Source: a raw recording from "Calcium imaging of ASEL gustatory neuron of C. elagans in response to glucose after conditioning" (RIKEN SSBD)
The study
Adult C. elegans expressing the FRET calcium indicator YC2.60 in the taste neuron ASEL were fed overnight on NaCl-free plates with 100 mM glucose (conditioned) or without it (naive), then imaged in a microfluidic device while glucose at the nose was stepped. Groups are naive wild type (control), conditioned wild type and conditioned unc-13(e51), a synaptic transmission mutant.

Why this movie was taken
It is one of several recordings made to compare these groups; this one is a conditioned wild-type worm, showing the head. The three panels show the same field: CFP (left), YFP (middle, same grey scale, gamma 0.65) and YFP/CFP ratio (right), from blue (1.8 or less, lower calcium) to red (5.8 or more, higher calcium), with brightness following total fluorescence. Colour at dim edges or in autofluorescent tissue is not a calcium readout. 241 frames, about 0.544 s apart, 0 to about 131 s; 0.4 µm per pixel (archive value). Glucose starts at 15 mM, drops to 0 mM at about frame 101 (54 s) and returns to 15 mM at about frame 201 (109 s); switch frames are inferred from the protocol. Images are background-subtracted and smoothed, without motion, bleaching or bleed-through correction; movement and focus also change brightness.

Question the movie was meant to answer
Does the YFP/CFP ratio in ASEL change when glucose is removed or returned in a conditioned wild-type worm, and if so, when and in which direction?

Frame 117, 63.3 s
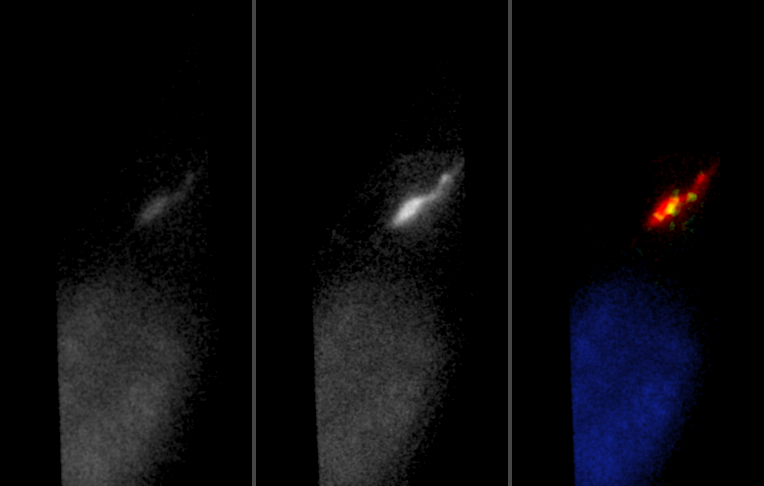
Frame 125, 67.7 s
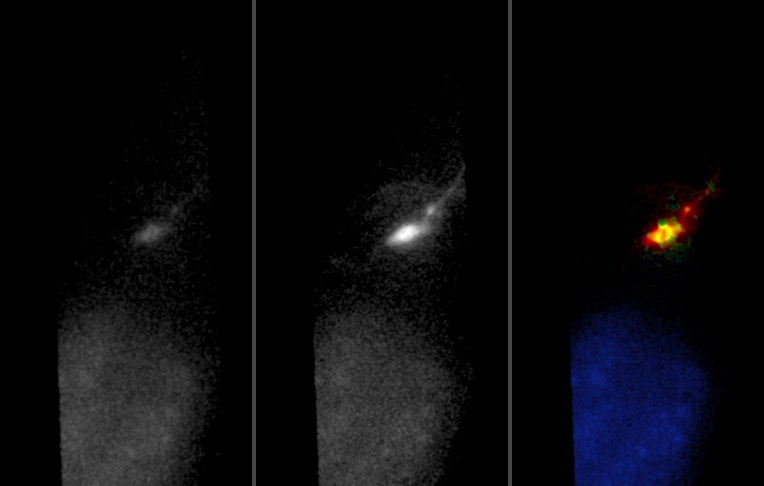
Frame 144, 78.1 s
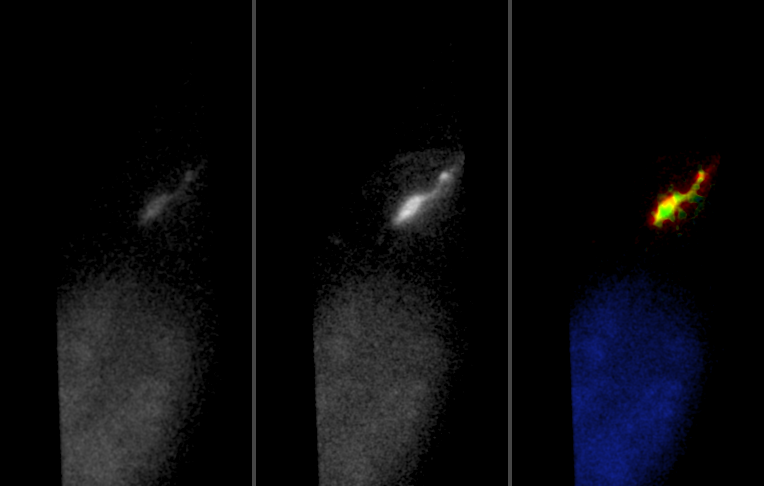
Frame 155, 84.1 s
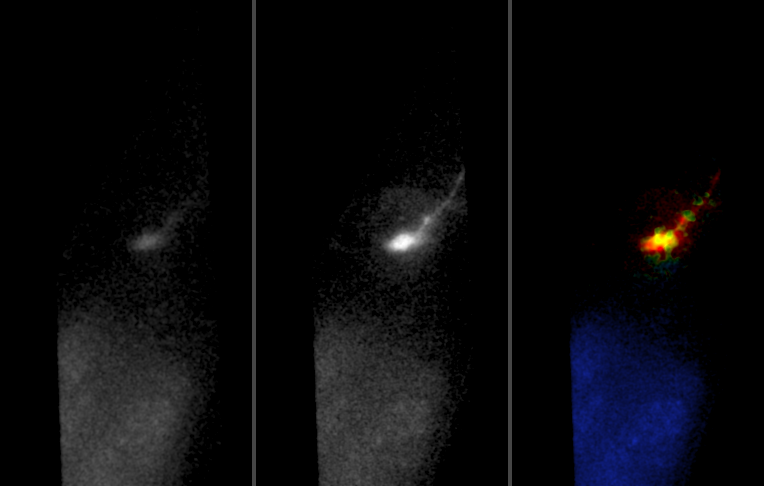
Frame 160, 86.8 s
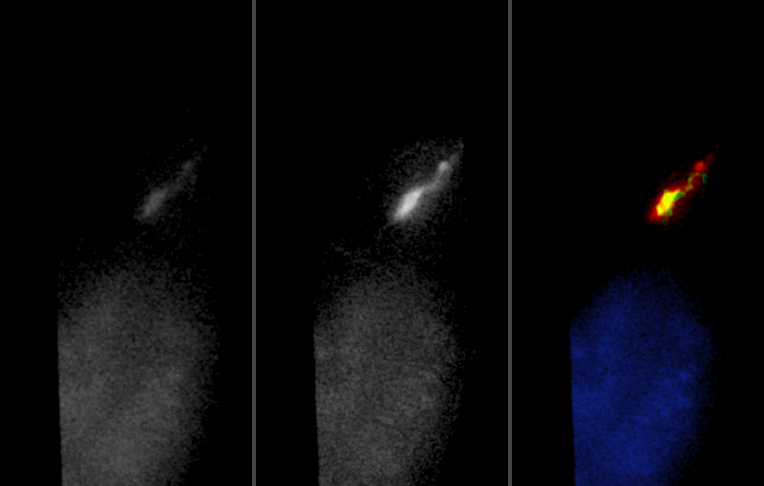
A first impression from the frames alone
Calcium plateau lasts as long as glucose is absent. Frames: apart from brief dips, the ratio stays near 5 from 56.8 s to 108.6 s and falls only after the inferred glucose return. Slow sensor release cannot hold it up, because the ratio drops to mid-scale within about 2 s of return. Inference: ASEL may report the continuing absence of glucose as well as the downward step, through non-inactivating calcium entry or a bistable membrane state. A caveat is that YC2.60 binds calcium tightly and may be close to saturation, so a flat ratio could hide a substantial calcium decline. The plateau spans the whole removal, so its natural end is unknown.

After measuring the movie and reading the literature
Taste neuron stays active while glucose is missing
In this worm, calcium in the taste neuron ASEL rises within about two seconds of glucose being taken away, stays raised with some sag and dips for about 54 seconds, and falls within seconds of glucose returning, as the source paper already reports.

The untested parts first: no movie holds glucose constant, switch frames are inferred, and nothing here tests channels, voltage or absolute calcium.

In this glucose-fed worm, ASEL calcium rises when glucose is taken from the nose and stays raised until glucose returns. The YFP/CFP ratio, measured from the grey panels and so free of colour clipping, climbs from 3.0 to 5.7 in five frames, with CFP falling and YFP rising as FRET requires. It then averages 5.4, 5.0 and 5.0 in early, middle and late windows. It is not flat: it sags 9% per minute, dips to 4.15, and keeps 76% or 90% of its early step depending on the late window chosen. At the inferred return it falls with a time constant of 3.4 s. The two switch steps are more than 2.5 times any other change in the movie. The observation is confirmed with those limits.

Rises at removal repeat in all five other movies opened. A plateau clearly bounded by both switches appears in three of them (condWT_13, condWT_8, unc13_8), partly in condWT_2, whose late dip is nearly as steep as its fall at return, and weakly in naive_5, whose fall begins before the return and whose plateau is rarely above its earlier spontaneous peaks. All six traces slope downward.

That ASEL reports continuing glucose absence, and not only the step, is supported for four of six worms. Slow sensor release is rejected by the quick fall. Partial saturation is not excluded, although the sensor still reports dips and starts falling promptly. The reader's mechanisms remain untested. Bistability is weakened by graded sag, dips and prompt reversal, but calcium is not voltage. Non-inactivating calcium entry is plausible because ASEL depolarises in an all-or-none, EGL-19-dependent way for as long as salt is applied; sustained receptor drive alone would suffice.

The finding is not new. The dataset matches PMC10503759 by protocol. Its Results say ASEL calcium remained high while glucose was low and rapidly dropped when glucose increased; Fig 2C is captioned as the average time course and Fig 2D quantifies the low-glucose period, higher after conditioning. Buffers were osmotically adjusted with glycerol. All that remains is why single worms differ in how far they adapt, for which six movies are too few; longer removals, a lower-affinity sensor and channel mutants would be needed.

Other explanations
1. Slow sensor release sustains a brief transient: about 3%. Against: the same cell decays with tau 3.4 s on return.
2. Near-saturated sensor hides a substantial calcium decline: about 20%, cannot be tested here. For: tight binding (established knowledge; no affinity value found). Against: the sensor reports dips (to 4.15 here, 2.60 in condWT_2) and begins to fall within about 1-2 s of return in this movie. Absolute calcium is unknown.
3. Bistable membrane state: about 10%, untested. For: ASEL shows all-or-none, EGL-19-dependent depolarisation lasting as long as salt is applied. Against: slow sag, partial dips and intermediate levels before removal; no persistence beyond the stimulus. Calcium is not voltage, so this does not exclude it.
4. Coincidental spontaneous activity: about 3% for this worm, whose switch steps are over 2.5 times any other. It is a real concern for the offset in naive_5 and the late dips in condWT_2.
5. Movement, focus or bleaching: under 3% for the plateau, since CFP and YFP step oppositely; more likely for small dips.
6. Osmotic response: under 5%; buffers were adjusted to 350 mOsm with glycerol. A glycerol response is not excluded.
7. Processing: single focal images, not projections. Per-frame background subtraction and smoothing could bias the ratio level, but local background subtraction keeps the shape and could not make two timed steps.

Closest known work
Nearest: PMC10503759 (opened, passages), the source; same finding, stated and averaged over 12-14 worms per group. What is left is only the single-worm variation in sag and dips, which the passages read do not describe.
PMC6401061 (opened, passages): ASEL patch clamp; all-or-none depolarisation to NaCl, continuing during application and needing EGL-19. Same neuron, sustained response; differs in stimulus (salt increase) and in measuring voltage.
PMC8429449 (opened, passages): ASEL calcium transients to NaCl, with desensitisation on exposure; different stimulus, 3 s exposures in the passages read.
PMC5705214 (abstract only): tonic versus phasic synaptic release in AWC-on and ASH.

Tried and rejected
My first trace for condWT_13 followed a bright bead at the upper end of the process, not the long main body (seen); remeasured on the main body it sags less (-9.3% against -16.5% per minute). condWT_8 has two bright bodies and I cannot say which is ASEL; both respond.
My first retention figures used frames 191-200, which include late rises here and in naive_5; frames 176-194 give lower values. Against the whole earlier mean, naive_5 keeps only 0.09.
Colour clipping as the cause of the flat top: rejected. Duplicate frames: none. Ratio change against soma speed: |r| at most 0.15. The conditioned-versus-naive difference was not tested (one naive worm). Searches for a separate report of sustained ASEL glucose responses returned only the source.

